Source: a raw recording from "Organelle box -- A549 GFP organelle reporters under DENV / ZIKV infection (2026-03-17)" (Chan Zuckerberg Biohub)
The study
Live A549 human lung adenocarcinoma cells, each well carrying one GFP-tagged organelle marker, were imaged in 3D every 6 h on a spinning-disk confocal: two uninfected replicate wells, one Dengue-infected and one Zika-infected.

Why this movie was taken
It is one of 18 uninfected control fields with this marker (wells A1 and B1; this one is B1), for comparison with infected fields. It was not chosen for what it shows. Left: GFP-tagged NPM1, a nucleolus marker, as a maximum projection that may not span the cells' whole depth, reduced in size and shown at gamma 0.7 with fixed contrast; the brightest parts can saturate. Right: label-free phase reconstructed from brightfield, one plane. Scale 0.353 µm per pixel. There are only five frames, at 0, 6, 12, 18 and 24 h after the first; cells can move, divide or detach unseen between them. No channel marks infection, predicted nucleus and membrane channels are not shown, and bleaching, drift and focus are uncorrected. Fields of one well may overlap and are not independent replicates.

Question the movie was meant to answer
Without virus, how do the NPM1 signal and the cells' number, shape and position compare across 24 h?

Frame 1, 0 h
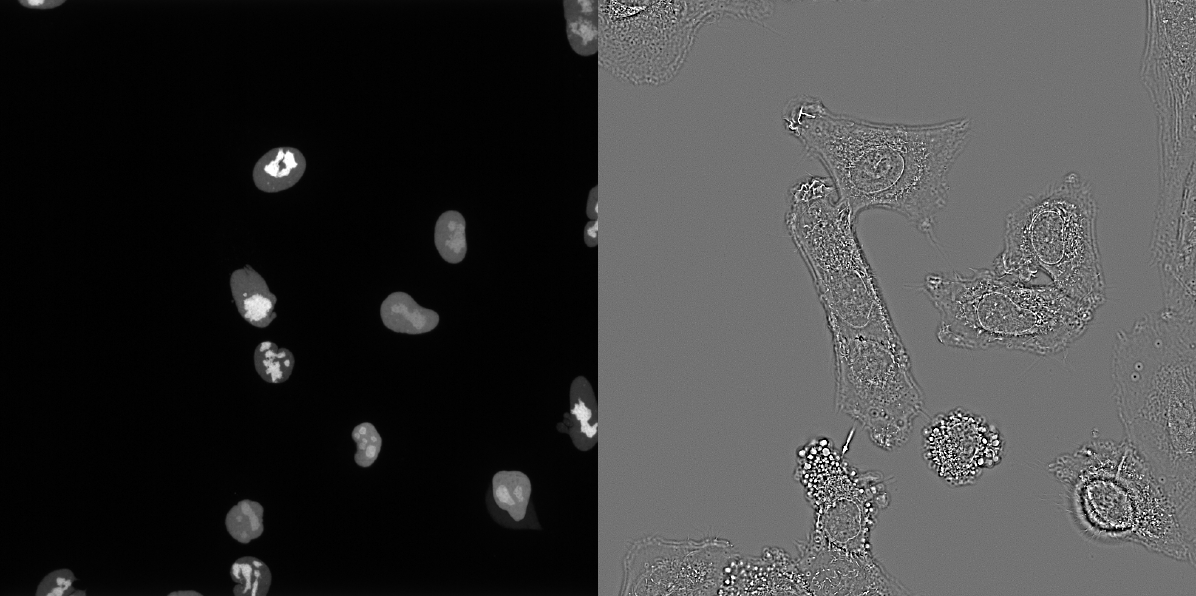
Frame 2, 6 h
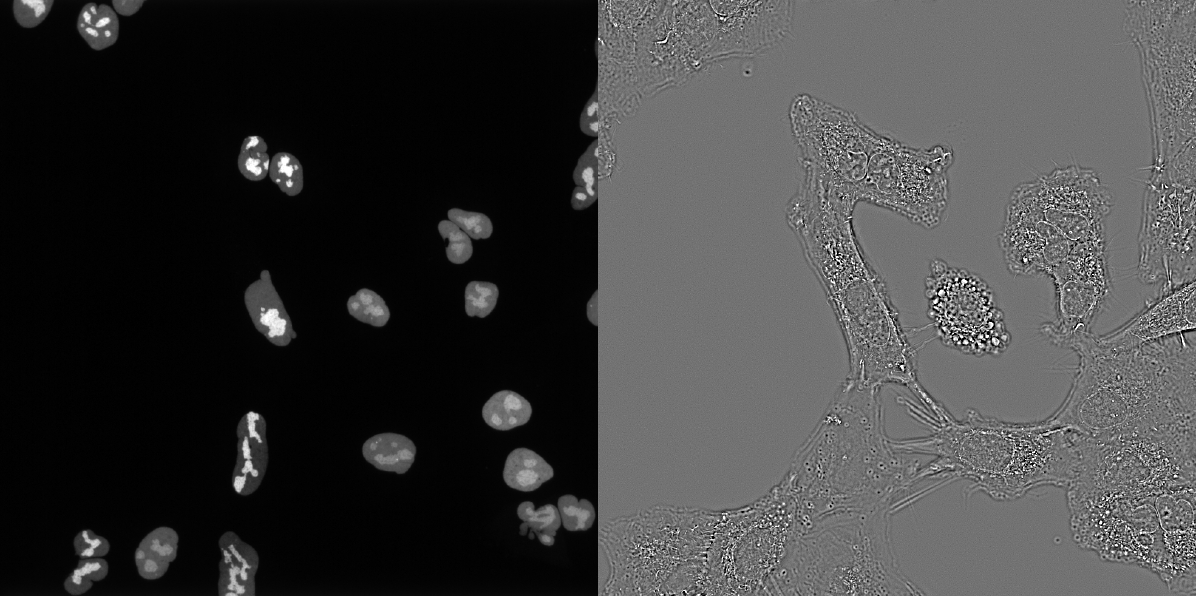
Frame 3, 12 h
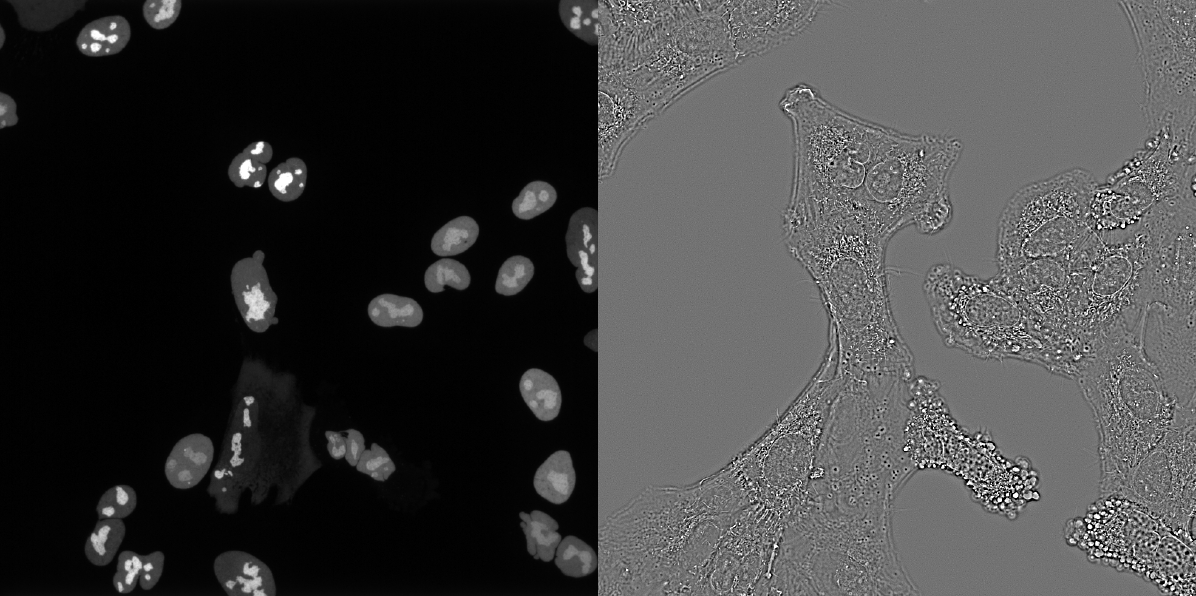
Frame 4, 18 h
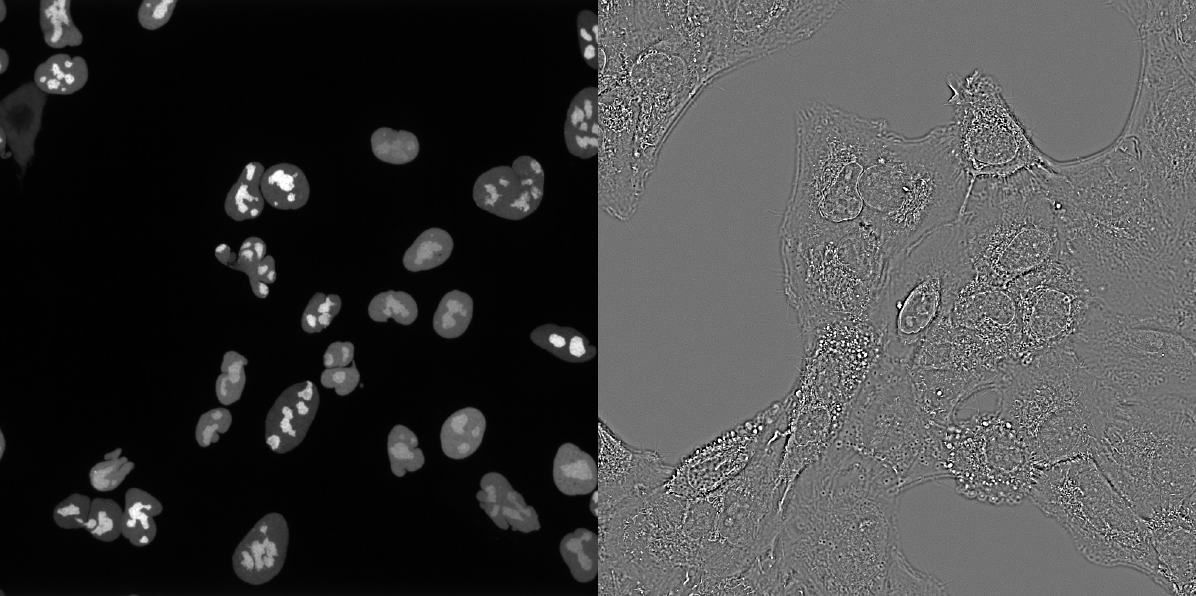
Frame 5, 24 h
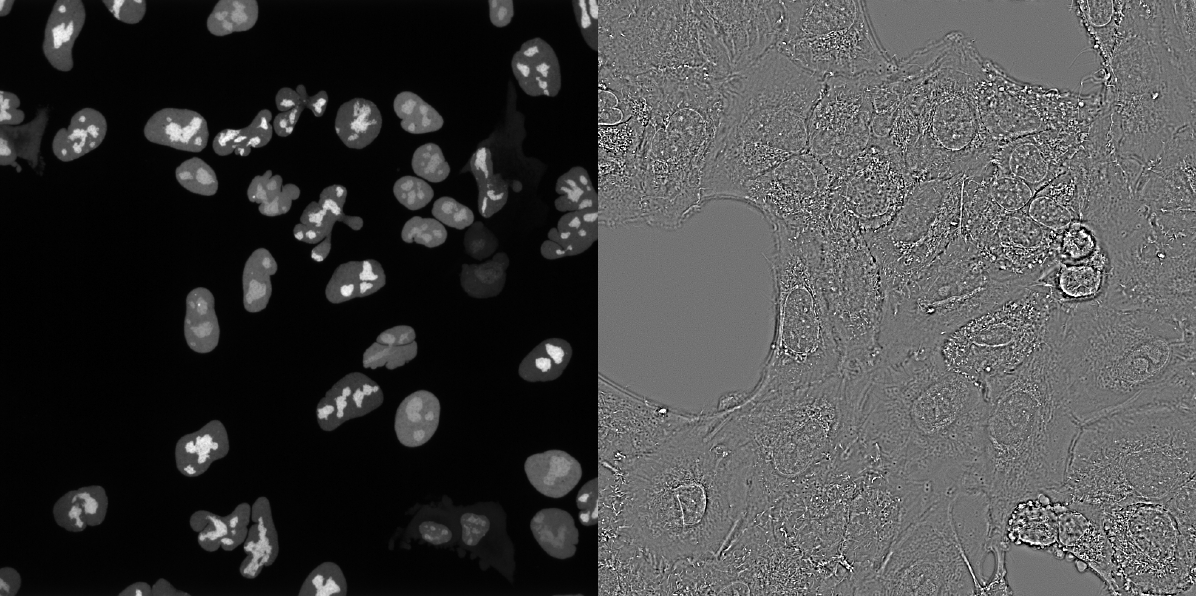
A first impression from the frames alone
Two NPM1 partition states coexist and appear to be kept through cell generations. Seen: in every frame some nuclei have intense irregular nucleoli in dark nucleoplasm, while others have weak, smoother nucleoli in brighter nucleoplasm. They lie close together at 24 h without obvious blending into one state. Notes found overlapping total NPM1. Known: NPM1 partitioning depends on its oligomerisation and on binding to RNA and proteins. Inference: the line may be a mixture of edited clones, for example tags on different alleles or isoforms or with small sequence changes, or may contain two heritable nucleolar states. Either would confound population averages used to detect viral effects.

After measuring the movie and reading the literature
Two kinds of cell in one nucleolus-reporter line
In one field of this A549 reporter line, 99 nuclear measurements fell into two separate groups (51 with NPM1 about 1.65 times denser in nucleoli than around them, 48 about 4.2 times, none between 1.95 and 2.85), and the weak group tended to have granular, vesicle-covered cell bodies; whether this difference is inherited, and its cause, are untested.

What cannot be tested comes first: with frames 6 h apart and no genotype or second marker, neither inheritance nor cause can be shown.

NPM1 builds the granular outer part of the nucleolus and is normally far denser there than in the nucleoplasm. The first reader saw two kinds of cell. The pixels agree in this field: 51 of 99 nuclear observations show about 1.65-fold enrichment and 48 about 4.2-fold, with none between 1.95 and 2.85. Low nuclei have dimmer nucleoli and brighter nucleoplasm at once, so NPM1 is distributed differently, not just scarcer. The gap survives matching for GFP, projected total and nuclear size. Edge sharpness and steady medians speak against focus and bleaching. A maximum projection makes absolute ratios approximate, but should not split equally sharp neighbours. Low nucleoli are not smoother.

Elsewhere the split is patchier and less clean. The low share at 24 h is 41% in one field of the other uninfected well and none in another field of this same well; single dengue and Zika fields also hold low nuclei. Intermediate nuclei make up 29 of 496 observations in the five other movies, so more than two classes may exist. Averages from few fields could therefore shift with the mixture alone.

Phase adds a second difference. Low cells have more granular, vesicle-rich cytoplasm in four of five testable movies; 24 of the 30 most granular observations in control fields are low. In the Zika field the link is absent (4 of 24). Granularity does not set the ratio: smooth and granular low cells both sit at about 1.65. That weighs against transient stress (PMC5133708), although among high cells the ratio does fall somewhat with granularity in two controls.

Stability is supported, inheritance only suggested. Of 114 automatic links, 105 keep class; the seven large jumps are probably mislinks, but not all proved so. All 25 putative sister pairs match, more than chance in main and ZIKV_1, though pairs repeat, may include binucleate cells, and share neighbourhoods.

The best explanation is a mixed pool of edited clones. Diverse genotypes among tagged cells are documented in iPSCs (PMC11037917), and altered NPM1 truncation, phosphorylation or oligomer state is known to change its partition (PMC5827731, PMC5838202). A long-lived non-genetic state remains possible. What is left as new is the discrete NPM1 split, with its visible cell phenotype, in this A549 line; I found no report of it in the searches made.

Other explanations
(1) Long-lived non-genetic whole-cell state. For: goes with granular, contracted morphology. Against: nothing specific; not separable from clones here. About 20%.
(2) Transient nucleolar stress releasing NPM1, with blebbing. For: NPM1 release is a hallmark of nucleolar stress (PMC5133708); low cells are more granular. Against: within the low class the ratio is the same in the smooth half (1.66, n=26) and granular half (1.65, n=25), Spearman -0.04; class medians do not drift. In favour again: within the high class, ratio falls with granularity in uninfected1_5 (-0.35) and uninfected1_8 (-0.39), so a weaker graded effect exists. About 10%.
(3) Cell-cycle phase. Against: area-matched nuclei still split; 98 of 99 observations are high in one growing field. About 2%.
(4) Focus, projection, threshold or saturation. Projection could change the size of a ratio, but not easily make nucleoplasm brighter and nucleolus dimmer in neighbours of equal edge sharpness. About 1%.
(5) Contamination with another tagged line. Not testable; about 2%.
Switching: 105 of 114 links keep class; two exceptions straddle the cutoff; seven large jumps remain. Those I viewed look like cell replacement, but I did not prove it for all.

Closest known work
Nearest opened: PMC11037917 (passages), split-mNeonGreen knock-ins in iPSCs; edited clones had diverse genotypes (intact tag, mutated tag, indels, WT) and clonal isolation is advised. Same: mixed genotypes among tagged cells. Differs: other genes and cells, brightness rather than nucleolar partition. Left as new: a discrete NPM1 partition split within an A549 line, with a phase-visible cell phenotype.
PMC5133708 (opened, passages): stress moves NPM1 to nucleoplasm; same direction, but acute and induced.
PMC5838202 (opened, passages): nucleolar and nucleoplasmic NPM1 pools, isoforms with weaker nucleic-acid binding; no cell classes.
PMC5827731 (opened, passages): NPM1 truncations change partition in droplets, phosphomimetics lower nucleolar partition; mechanism only.
PMC13663732 (opened, passages): tyrosine-phosphorylated NPM1 is mainly nucleoplasmic; no bimodal population in the passages read.
PMC5707013 (abstract only): isoform R2 lacks the exons for nucleolar localisation.
PMC12346671, PMC9889345 (not opened): clonal variability and selection of knock-ins.

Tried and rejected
Focus, bleaching, saturation and thresholding as causes. GFP amount and nuclear size as hidden drivers. Smoother nucleoli in the low class: not found. Infection as cause: present in uninfected wells. Clustering as a general rule: only main and ZIKV_1. Granularity as the driver of the low ratio: no correlation within the low class in main. Granularity as a class marker in every movie: fails in ZIKV_1. My first wording, that nearly all vesicle-coated cells are low, is narrowed to 24 of 30 in controls. Crowding as the whole cause of granularity: with neighbour distance 40-90 px, low 47.0 vs high 38.5. Lineage tracking: not possible at 6 h. Two runs stopped on a formatting error and were redone; an eleventh search was refused.

